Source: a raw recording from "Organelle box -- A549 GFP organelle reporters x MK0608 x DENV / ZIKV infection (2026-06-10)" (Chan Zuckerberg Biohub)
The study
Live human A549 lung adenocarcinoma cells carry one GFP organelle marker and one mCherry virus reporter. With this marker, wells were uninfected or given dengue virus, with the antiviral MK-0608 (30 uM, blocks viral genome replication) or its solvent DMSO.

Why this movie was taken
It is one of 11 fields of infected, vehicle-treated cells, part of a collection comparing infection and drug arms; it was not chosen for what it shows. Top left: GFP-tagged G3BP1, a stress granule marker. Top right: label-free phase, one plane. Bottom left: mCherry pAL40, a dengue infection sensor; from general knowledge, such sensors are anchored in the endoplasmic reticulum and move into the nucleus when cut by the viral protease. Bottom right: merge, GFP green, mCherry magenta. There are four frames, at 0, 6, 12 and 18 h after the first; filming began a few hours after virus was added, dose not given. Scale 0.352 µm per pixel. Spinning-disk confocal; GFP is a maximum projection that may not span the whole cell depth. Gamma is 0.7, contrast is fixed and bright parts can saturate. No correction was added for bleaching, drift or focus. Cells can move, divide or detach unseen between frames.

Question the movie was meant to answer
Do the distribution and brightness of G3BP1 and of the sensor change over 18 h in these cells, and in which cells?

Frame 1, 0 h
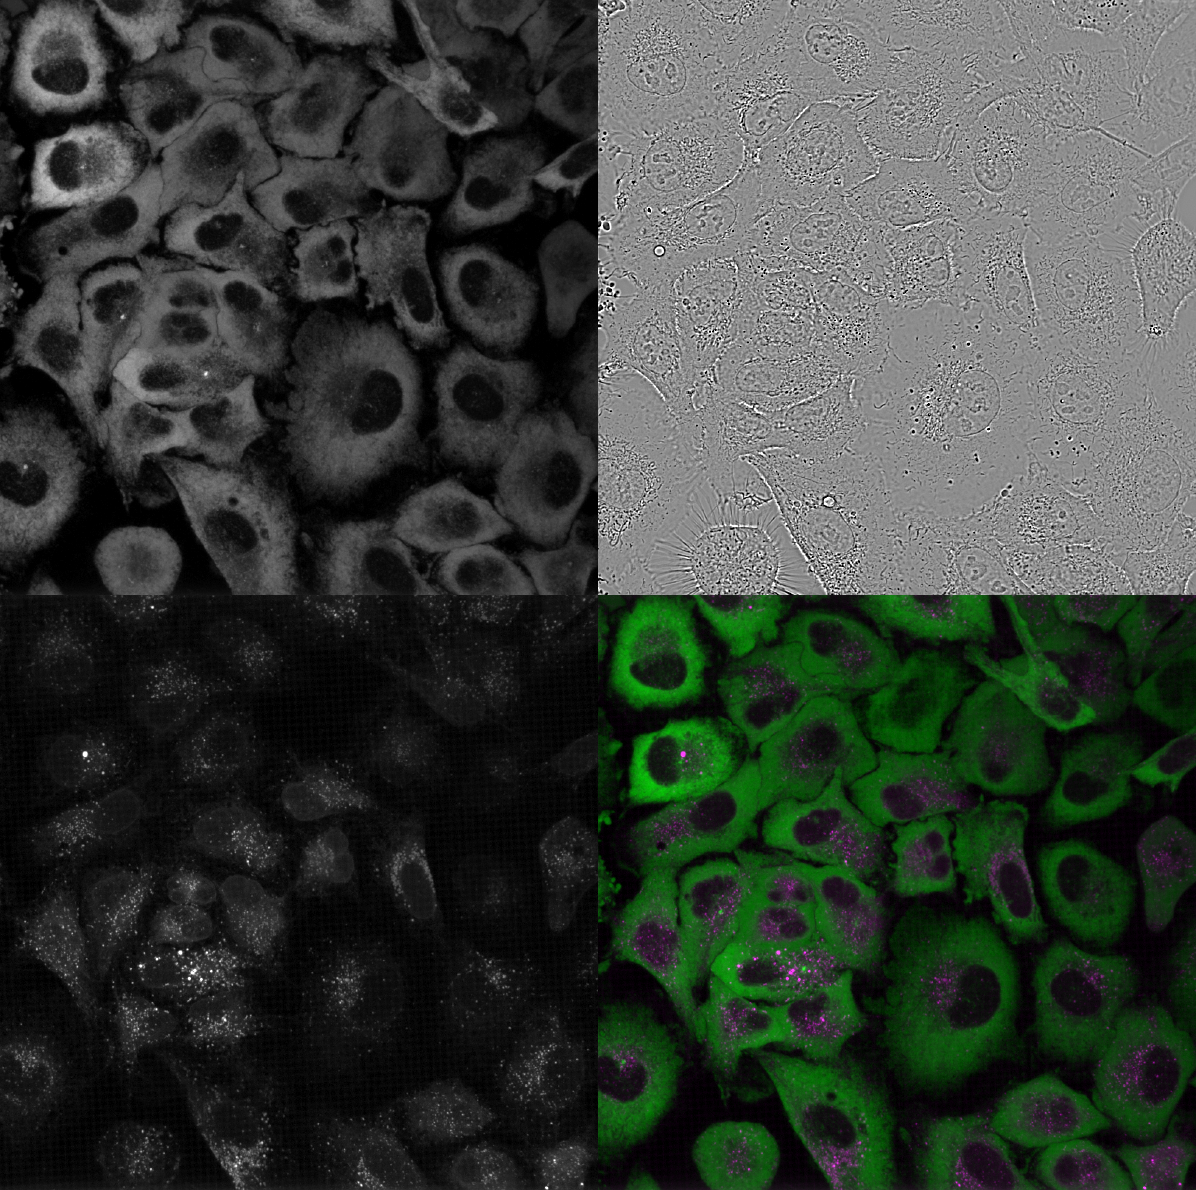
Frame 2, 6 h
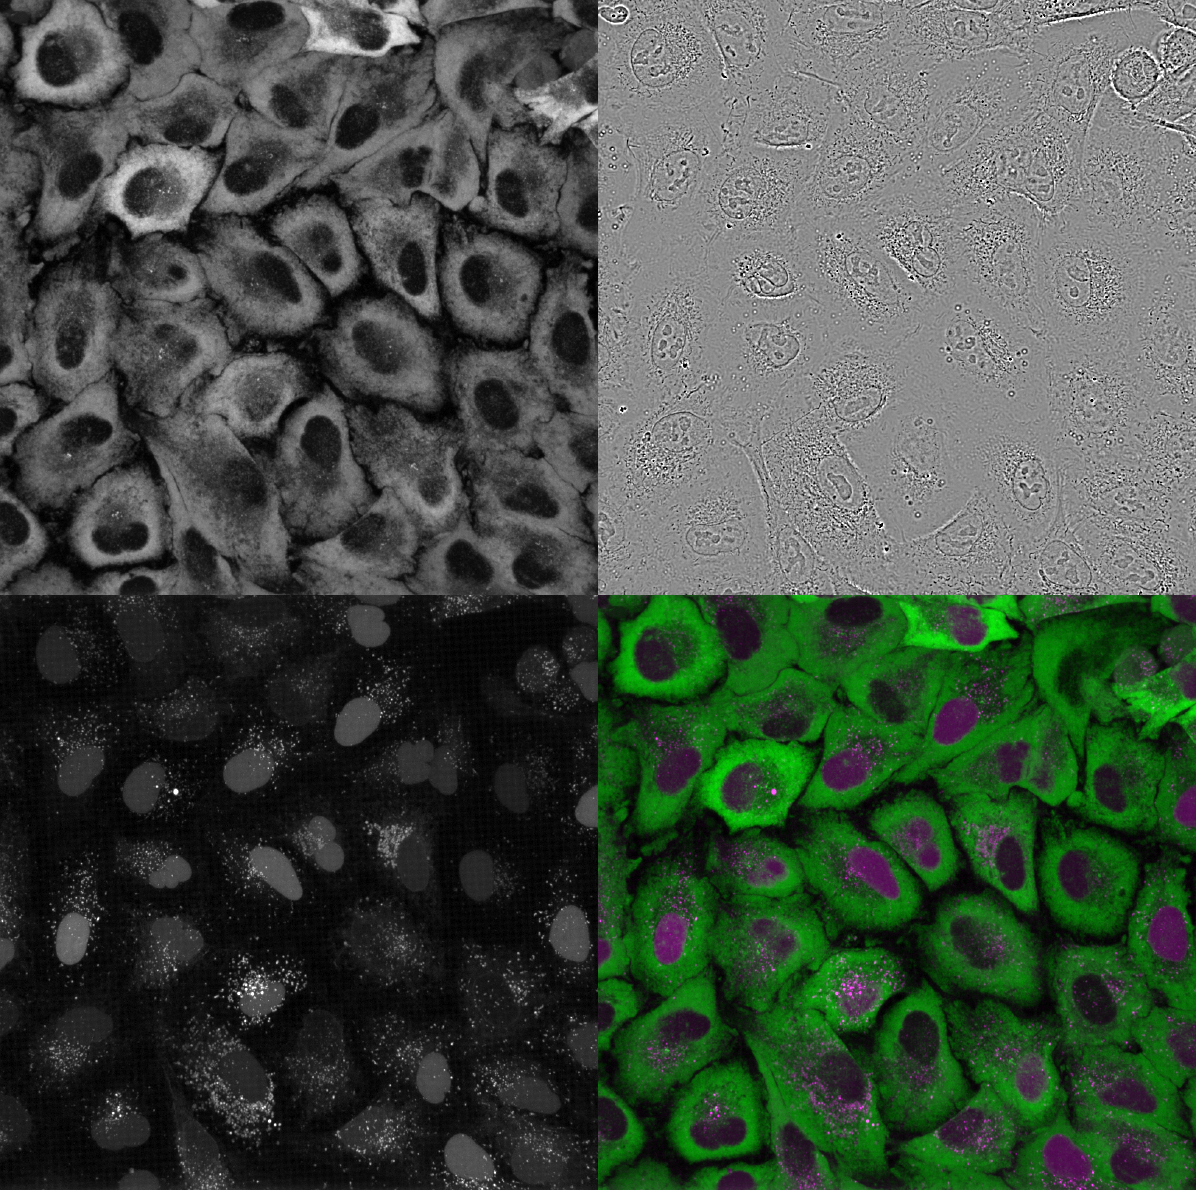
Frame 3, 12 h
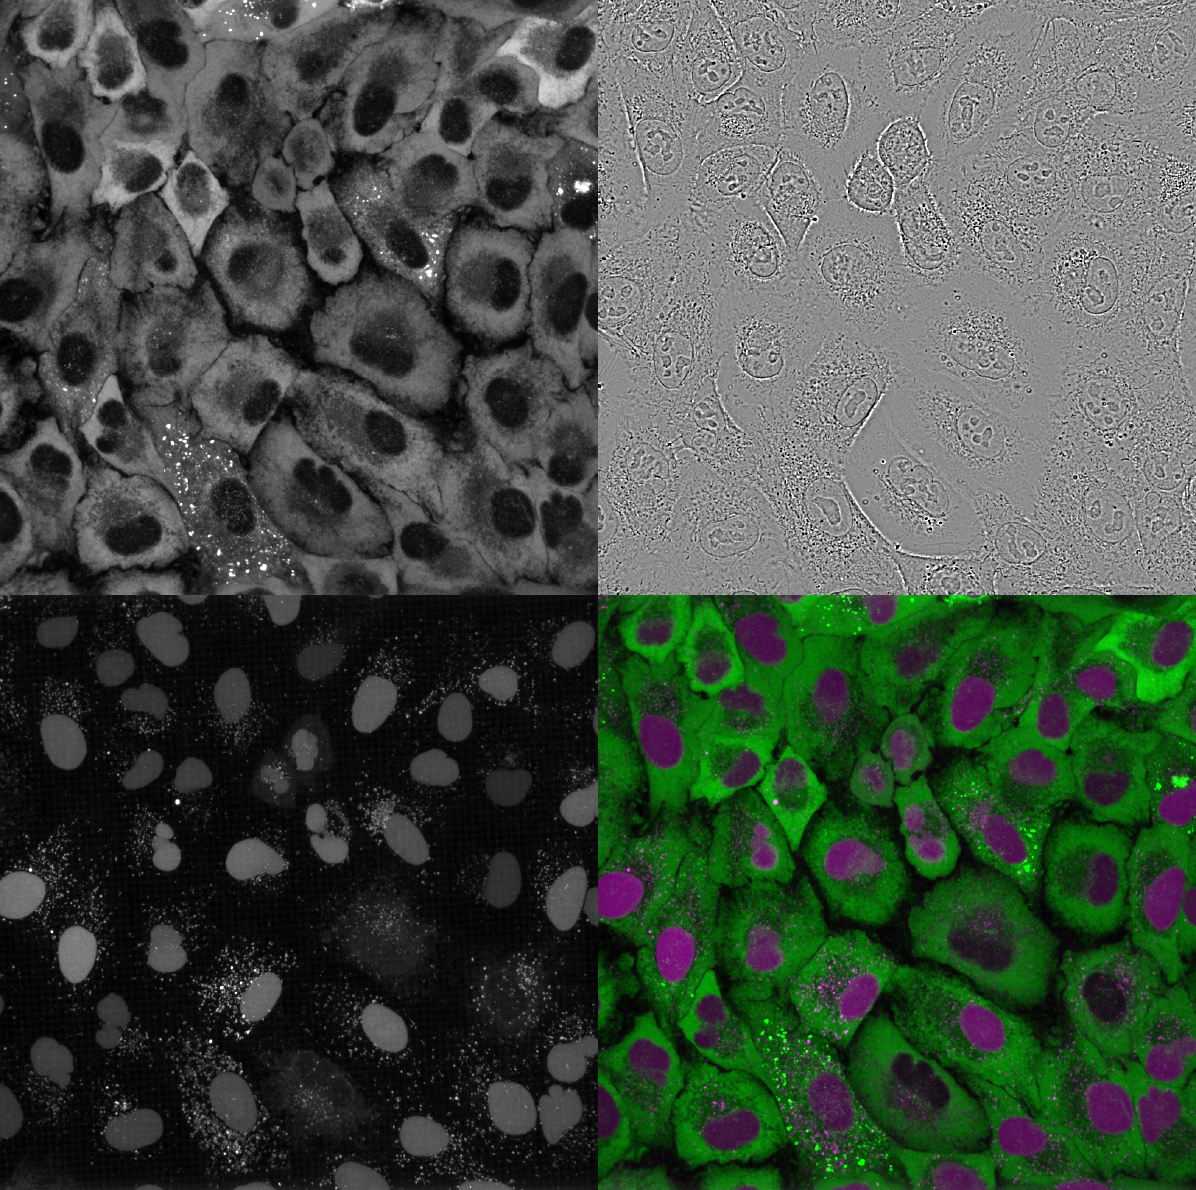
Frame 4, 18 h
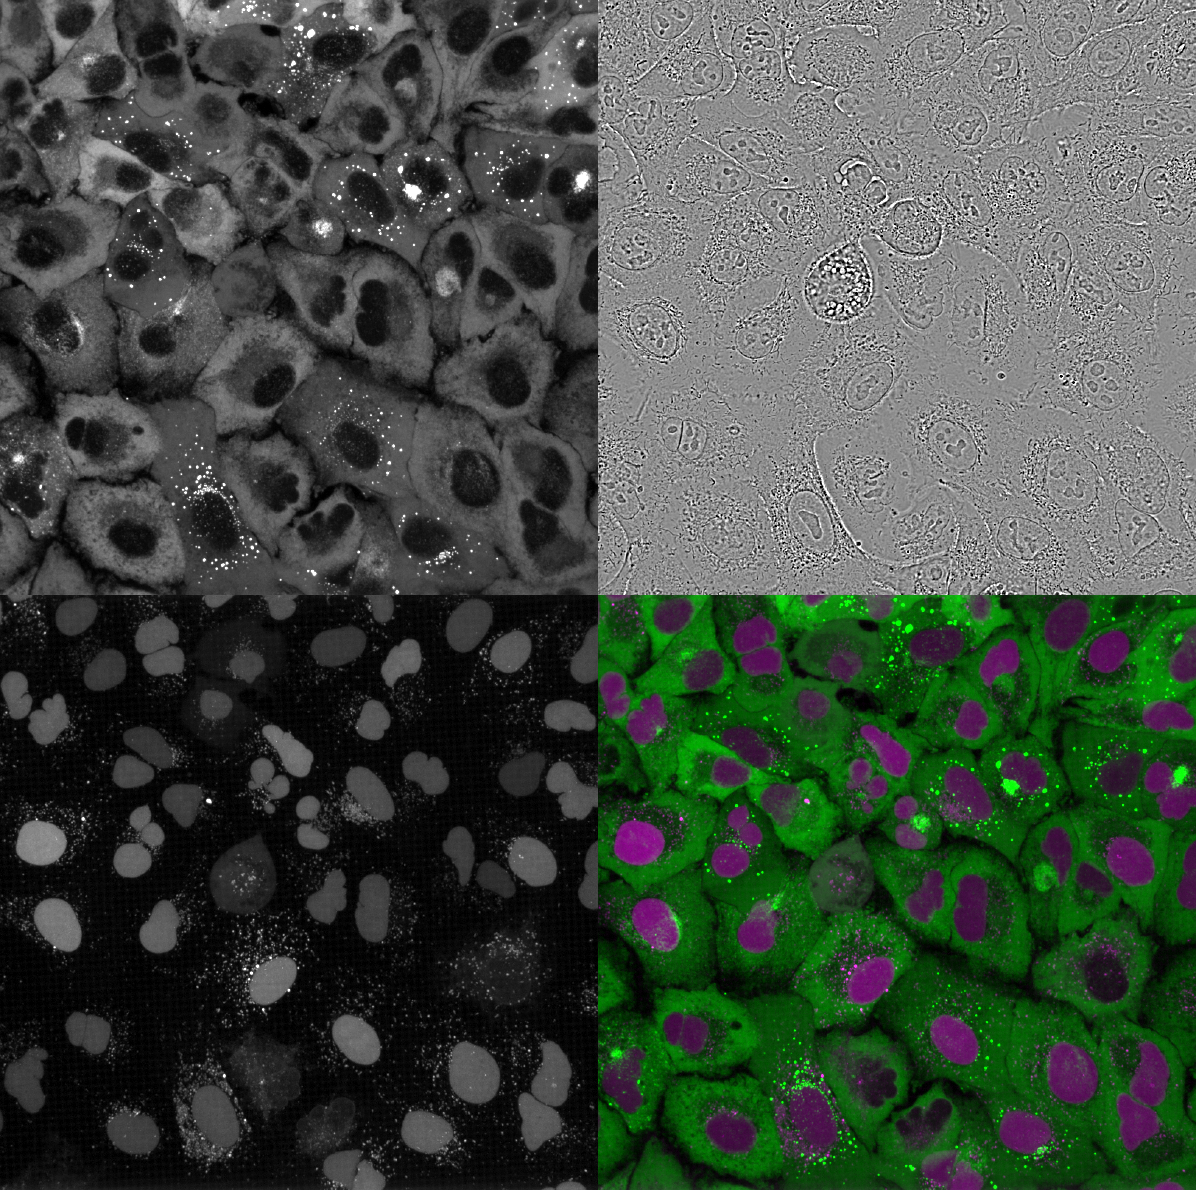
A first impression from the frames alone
A large juxtanuclear G3BP1 mass sits in nuclear clefts, distinct from the scattered round granules. Seen: at 18 h several cells hold one irregular, sometimes ring-like or hazy G3BP1 body, far larger than the 1-2 µm foci, pressed into a nuclear indentation or between nuclear lobes. Some have few or no scattered foci, while another has a bright clump together with many. A similar clump is present at the field edge at 12 h and probably persists. Known: canonical stress granules are usually scattered round bodies, whereas aggresomes gather near the centrosome and can indent the nucleus. Inference: there may be two routes, coalescence of granules in cells that have foci, and direct collection of G3BP1 at the centrosome or a viral replication area in cells that lack them. The cleft position may also link the mass to nuclear shape.

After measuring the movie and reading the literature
Stress-granule protein gathers beside nuclei in dengue-infected cells
Late in dengue infection, about 16 of roughly 114 infected lung cells in three fields of one well held a body of the stress-granule protein G3BP1, mostly 4 to 10 micrometres wide, beside the nucleus; none was seen in one uninfected and two antiviral-treated fields.

What cannot be tested comes first. There is no marker for viral RNA, the centrosome or aggresomes, no z-stack, and a frame only every 6 h. So the nature of the mass, its mode of growth and whether it is one body or packed foci stay open.

What is seen: by 18 h about 16 of roughly 114 sensor-positive cells, in three infected, vehicle-treated fields of one well, carry a G3BP1 mass beside the nucleus. The six clear ones in the main field are 6-9 um across and 1.5-3.9 times the local cytoplasm, four of them saturated. One is present at 12 h at the field edge and probably persists. I saw none in one uninfected and two MK-0608 fields, 12 frames. Picking was by eye and unblinded, with one well per arm.

The automatic evidence is weaker. A loose detector gave 65 hits in six late infected-vehicle frames and 37 in six late control frames, mostly cell edges. Only a strict cut, chosen after looking, gave 13 against 0, and that is about nine cells once clumps and repeats are removed. Two other measures failed.

Could the processing have produced it? Thick cytoplasm is unlikely for bright masses, because the region beside the nucleus is normally dimmer in G3BP1 than the cytoplasm, 0.56-0.75 times in every frame. The maximum projection and image reduction could, however, merge separate foci into one apparent mass, and gamma and saturation hide texture. The hazy masses are the least safe.

The cleft claim mostly fails. Only 5 of 24 entries combine a lobed nucleus with half or more of the mass inside its hull. Mass-bearing nuclei are slightly less convex (0.92 vs 0.96), in a biased sample. Two cells had lobes or a notch before the mass; a third may have become more indented with it. Lobed nuclei abound in mass-free controls.

The two-route idea is untested. One probable cell tightens from a loose cluster to a compact body, and three masses have few or no granules. One mass is no longer at its place 6 h later.

Many MK-0608 cells have nuclear sensor at 18 h without a mass, which hints at a need for genome replication, but slower infection would look the same.

A replication-area assembly and a centrosomal deposit fit about equally. Sensor puncta and phase texture show no consistent signature. The nearest paper opened, PMC10830107, found G3BP1 not enriched in Zika and West Nile replication organelles in A549 RNase L-knockout cells; another found it with Zika replication complexes in Huh7. New, if anything, is the appearance and timing of the mass in live dengue-infected cells. Xia et al. 2015, cited in a check, was not available and may already show it.

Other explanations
1. Thick or rounded cytoplasm in projection: unlikely for bright masses (about 5%), since the zone is normally dim and mass-free controls have lobed nuclei too. Less safe for hazy ones (406,87) and (444,280), whose ratios are 1.5-1.8 (about 20%). One round body, C3_11 (270,350), looks like a rounded or engulfed cell and was left out; C3_4 (455,115) is a bright streak with no sensor-positive nucleus beneath it, probably a fold, also left out.
2. Several foci at different depths merged by the maximum projection and size reduction: cannot be excluded; (442,556), C3_11 (503,203) and C3_4 (257,458) show resolved foci.
3. Fusion of granules: 1 probable cell, C3_4, loose 57 um2 cluster at 12 h, tighter 42 um2 body at 18 h. Not watched.
4. Direct gathering: 3 masses with few or no foci, C3_4 (206,309), main (444,280), (406,87). A granule stage between frames is possible. C3_4 (206,309) has no mass at that place at 18 h, so masses may be transient or the cell moved or divided.
5. Nuclear shape: 2 cells had lobes or a notch before a mass (main 322,228; C3_4 206,309), against the mass causing the cleft in those two; (412,190) may have become more indented, which goes the other way.
6. Mitotic exit or dying cells: possible for C3_4 (203,203), where rounded cells lay at 12 h.
7. GFP-G3BP1 artefact or well/batch difference: not excluded.

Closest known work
Nearest opened: PMC10830107 (opened), A549. Same: cell type, flavivirus, G3BP1 granules and large irregular G3BP1-viral RNA condensates (the latter with SARS-CoV-2). Differs: G3BP1 not enriched in ZIKV/WNV replication organelles; no single juxtanuclear body in dengue in the passages read. Left as new: only the appearance and timing of that body in live dengue-infected cells.
PMC6613768 (opened): G3BP1 with ZIKV dsRNA, NS5, envelope and replication complexes in Huh7; fixed cells, other virus.
PMC4081823 (opened): G3BP1 with dengue RNA in Huh7, in puncta by the Figure S6 legend.
PMC13336449 (opened): dengue/Zika sfRNA condensates of about 1 um with G3BP1; masks a juxtanuclear viral RNA compartment separately.
PMC11234502 (opened) and PMC11962251 (opened): reviews; the second cites Xia et al. 2015, whose title reports G3BP1 granules in dengue-infected human lung epithelial cells. Not opened; it could show this.
PMC9640912 (opened): similar sensor; perinuclear ER signal rises with dengue; no G3BP1 in the passages read.
PMC9033585 (abstract): aggresome at the centrosome. PMC12282152 (abstract): an arterivirus recruits G3BP1 to replication sites without true stress granules.

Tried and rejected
Opening-based detector: flagged edges in all arms and missed the brightest masses. G3BP1 ratio at sensor-puncta density peaks (call 24A): only 5 peaks above 1.4 in 12 infected-vehicle movie-frames (one of them at 0 h) and none in controls; it gave 0 in the main movie at 18 h, where six masses are visible, so it cannot count them. A check detector: poor at the loose cut (65 vs 37), separating only at a cut chosen afterwards. Phase texture and sensor enrichment: no consistent signature. Automatic lobing count: unreliable where the sensor is not nuclear. Last literature search refused, allowance used.

